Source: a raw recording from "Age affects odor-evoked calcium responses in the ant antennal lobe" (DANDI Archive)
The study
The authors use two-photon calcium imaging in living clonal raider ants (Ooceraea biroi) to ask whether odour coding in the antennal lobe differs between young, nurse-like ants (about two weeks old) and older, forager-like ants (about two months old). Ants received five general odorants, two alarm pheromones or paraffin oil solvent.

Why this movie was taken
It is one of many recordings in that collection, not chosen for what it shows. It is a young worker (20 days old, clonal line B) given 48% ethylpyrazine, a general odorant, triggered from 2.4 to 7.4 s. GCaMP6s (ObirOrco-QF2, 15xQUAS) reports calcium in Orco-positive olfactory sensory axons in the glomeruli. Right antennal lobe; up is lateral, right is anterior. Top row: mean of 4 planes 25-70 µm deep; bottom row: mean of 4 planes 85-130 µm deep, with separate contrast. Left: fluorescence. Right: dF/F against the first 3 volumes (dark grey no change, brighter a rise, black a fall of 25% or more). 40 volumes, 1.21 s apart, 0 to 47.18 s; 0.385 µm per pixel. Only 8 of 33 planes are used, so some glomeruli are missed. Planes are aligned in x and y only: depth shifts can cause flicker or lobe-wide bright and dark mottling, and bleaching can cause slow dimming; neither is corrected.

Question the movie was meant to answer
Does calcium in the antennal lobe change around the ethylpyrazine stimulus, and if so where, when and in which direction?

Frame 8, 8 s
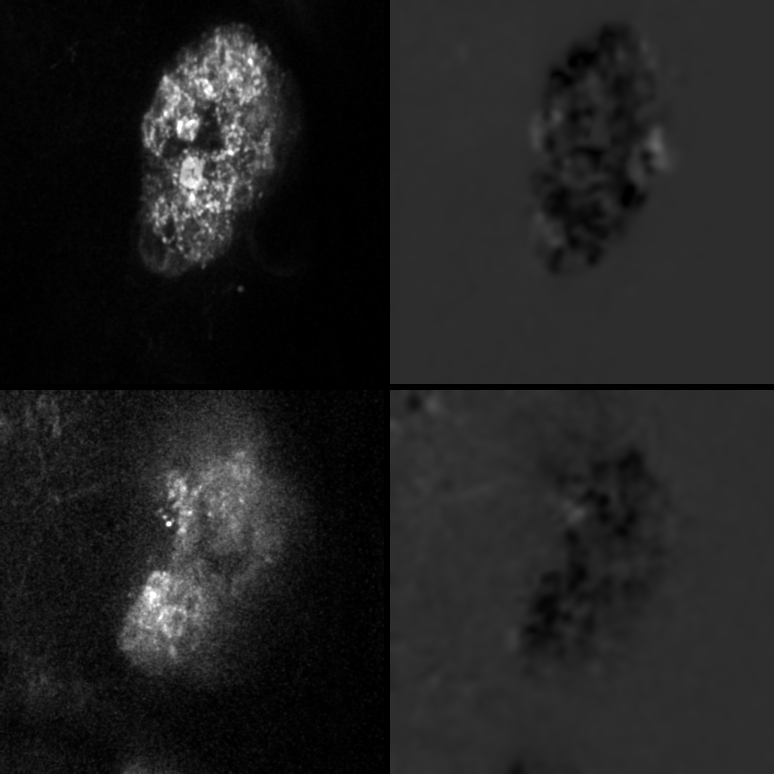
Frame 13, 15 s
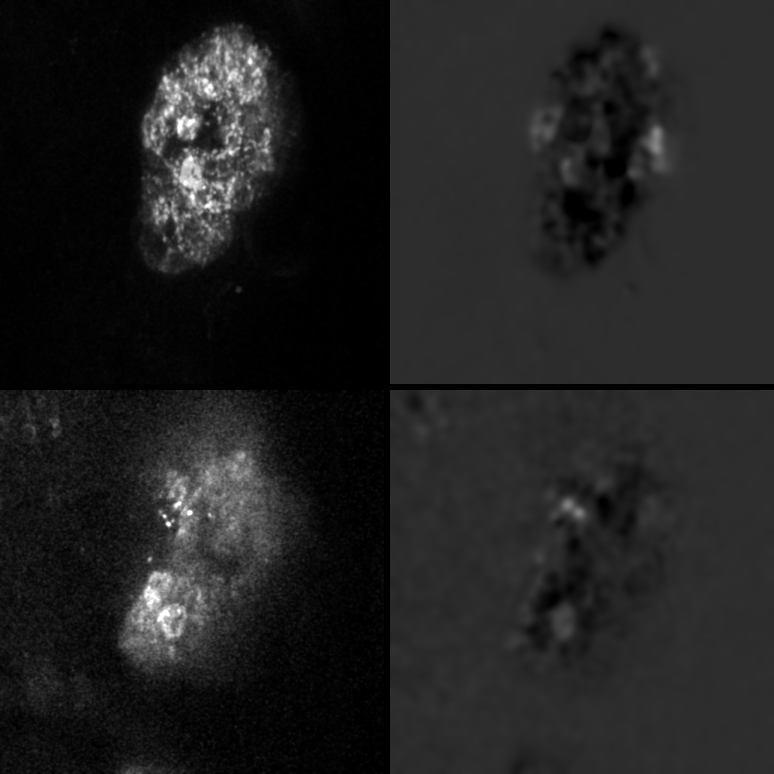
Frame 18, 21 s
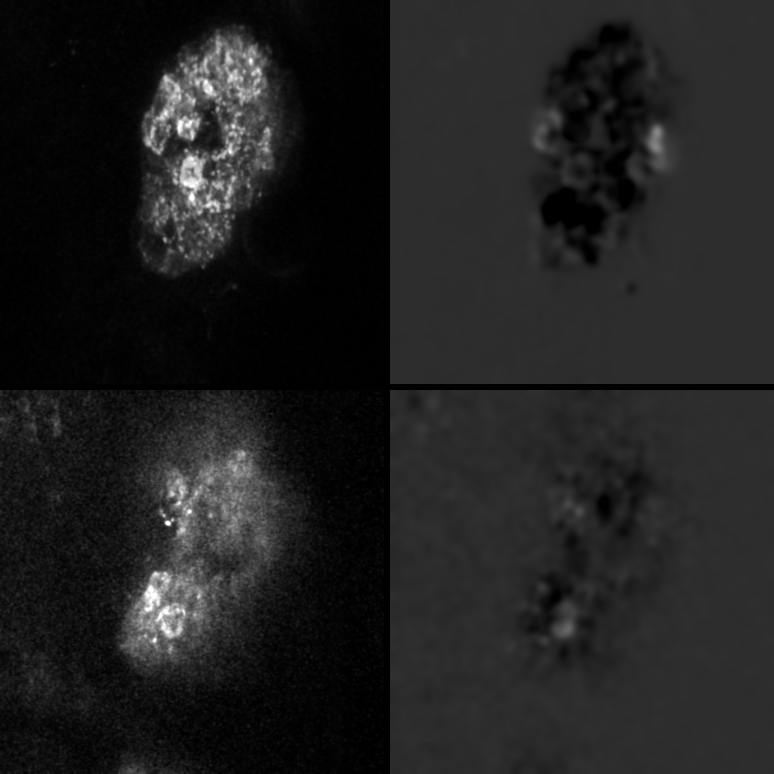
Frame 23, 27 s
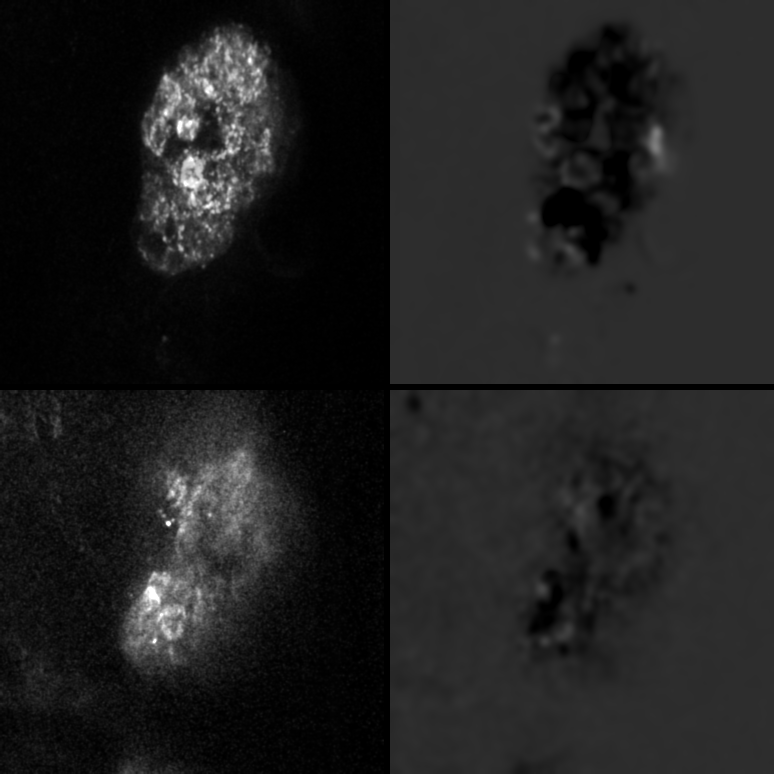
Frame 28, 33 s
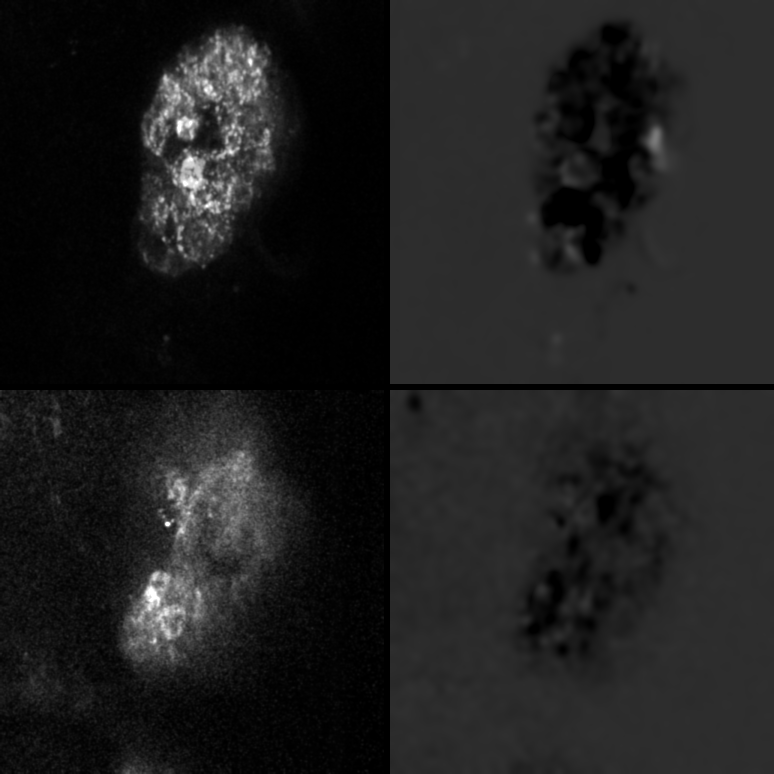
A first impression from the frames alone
One anterior group of axon terminals stays raised for about 40 s after a 5 s odour trigger. Seen: a focal dF/F rise starts at about 6 s, reaches about 45% by 11 s (from the notes) and is still about 20% at the end, while most of the lobe falls about 20% below rest. It is out of step with the flickering spot outside the lobe and returns after the 42-44 s displacement. The notes say it recurs with ethylpyrazine but not with propionic acid. Known: GCaMP6s decays within a few seconds, so the sensor alone cannot hold the signal this long. Inference: the neurons keep firing, the odour lingers, or terminal calcium clears slowly. After correcting for the general dimming, the true rise could be larger and decay less. Caveat: the tissue is dim and at the lobe rim, so a small change in sampled depth gives a large fractional change.

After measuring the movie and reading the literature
An ant odour response outlasts its five-second puff
After a five-second puff of ethylpyrazine, one small group of smell-nerve endings at the front edge of one ant's antennal lobe stayed bright for about 40 seconds in both of the two trials examined, while another group responding to the same puffs faded faster; a slow shift in depth is unlikely but could not be ruled out.

Three tests that the calcium reading needs could not be run: registration in depth, a solvent trial, and measurement of odour at the antenna. The claim kept is narrow: in 2 of 2 ethylpyrazine trials of one ant, one anterior site stayed bright for about 40 s after a 5 s trigger, and in 0 of 1 propionic acid trial.

The brightening is in the pixels. A rim site about 18 um across starts to climb at about 6 s, reaches +55-62% by 11 s and is still mostly +21-35% at 28-41 s. An ROI drawn in either trial finds it in the other: +0.49 falling to +0.27, and +0.47 falling to +0.30. Because the lobe dims by 22%, the fraction kept late is 56% uncorrected and 86% against the lobe.

Two facts favour calcium: recurrence with the odour, and a fall with propionic acid. Sideways movement explains almost none of it. Several measurements favour depth change instead. The outer part of the site brightens strongly when the brain is displaced at 42-44 s, although the inner part dims. Texture at the site changes more at onset than in most control patches. The site's starting brightness differs by trial, 468 to 648 units. The repeat trial has a displacement at 4.8 s, and elsewhere motion gives late values up to 0.48-0.54, not far below the 0.61-0.71 here. The movie averages four planes 15 um apart, so a glomerulus of this size is sampled by about one plane. Averaging can dilute a response, and a depth step can imitate one. I put depth change at about 22%.

If it is calcium, the sensor alone is unlikely to set the duration, since a posterior site responding to the same puffs loses its raw rise by 34-41 s in both trials. That contrast is not exclusive: some other sites also decay slowly. Nor does it separate lingering odour from slow receptor shut-off. Slow decay with propionic acid, 3-hexanone and in other ants suggests something general, such as the 48% dose or delivery. Continued firing is untested.

The source paper scores ethylpyrazine glomeruli from frames 9-14 and plots long traces only for six focal glomeruli; I found no mention of this duration. The nearest paper opened, PMC4735300, shows fly receptor neurons firing for minutes after a short puff and cites similar pyrazine ligands. What is left as new is the case in one clonal raider ant, with cause unknown.

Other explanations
1. Slow or stepwise depth change of rim tissue (about 22%). For: the site is at the dim lobe rim; the outer part brightens when the brain is displaced; texture changes at onset; the repeat trial has a displacement at 4.8 s; in propionic acid the same rim falls by up to about 0.3, possibly by depth change. Against: same site and slow onset in 2 of 2 ethylpyrazine trials, absent in the propionic trial, inner part falls on displacement and recovers.
2. Bleaching (under 3% for the rise): cannot make +50-60% raw, but makes the true decay uncertain (0.56-0.86 of plateau kept).
3. GCaMP6s decay alone (under 3%): established knowledge puts it at seconds, and another site with the same sensor falls faster.
4. Lingering odour against slow receptor shut-off: undecided. Different decays under one puff do not separate them, because a sensitive or saturated receptor stays on longer as odour clears. Slow signals to propionic acid (half-decay 26-30 s at its lateral sites), 3-hexanone and in other ants favour a general cause such as dose or delivery.
5. Air-flow or valve response (about 4%): the propionic trial has the same type of valve switching without a rise (1 trial); the solvent test could not be run.

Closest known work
Nearest opened: PMC4735300 (passages read). Fly Or42b neurons fire for minutes after a 0.5 s pulse of methyl 2-propenoate, and the paper says this resembles pyrazine ligands for Or33a and Or59b, citing Montague et al. 2011. Same: response far outlasts the puff, depends on odorant and receptor. Differs: fly, spikes from single sensilla, residual odour argued to be less likely. Left as new here: the case in clonal raider ant sensory axons, 1 ant, mechanism untested.
PMC3116233 (Montague et al. 2011): tried, not in the open collection; known only from that citation.
PMC4994068 (passages read): high odour dose gives sustained fly sensory neuron activity; lingering odour or cascades left open. Shorter times.
PMC2841603 (passages read): Camponotus projection neurons, 1 s odour, return over several seconds, some with a prolonged tonic component.
PMC5960692 (passages read): fly sensory axons with responses prolonged past odour offset.
PMC3226658 (passages read): 5 s odour recruits calcium stores in fly sensory terminals.
PMC11265976: source paper, as above.

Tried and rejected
- In-plane patch shift as the cause: predicts almost none of the rise.
- Motion components from the propionic trial: no rise predicted, but no positive control, so not counted.
- 'The site falls on displacement, so depth cannot raise it': rejected. True of the ROI mean and the inner part, but the outer part rises strongly.
- 'Only the anterior site is sustained': rejected. In the repeat trial a deep site (226, 164) never half-decays before the end and another (58, 229) does so only at 41.1 s; in this movie (148, 146) half-decays at 38.7 s. Some of these may be motion.
- Anterior half-decay: at (140, 266) it is listed as 42.4 s only because of the displacement; in the repeat, (158, 265) half-decays at 38.7 s while (141, 254) does not.
- Fast decay in rec_16042546 as a contrast: coincides with a depth shift at 9.7-15.7 s, so not used.
- Carry-over between trials: baselines differ, but trial order was not available.
- An exact decay constant: 26-67 s here and 33-109 s in the repeat, depending on reference, so not claimed.
- Flickering spots outside the lobe (33 raw units at (13, 42)): ignored.

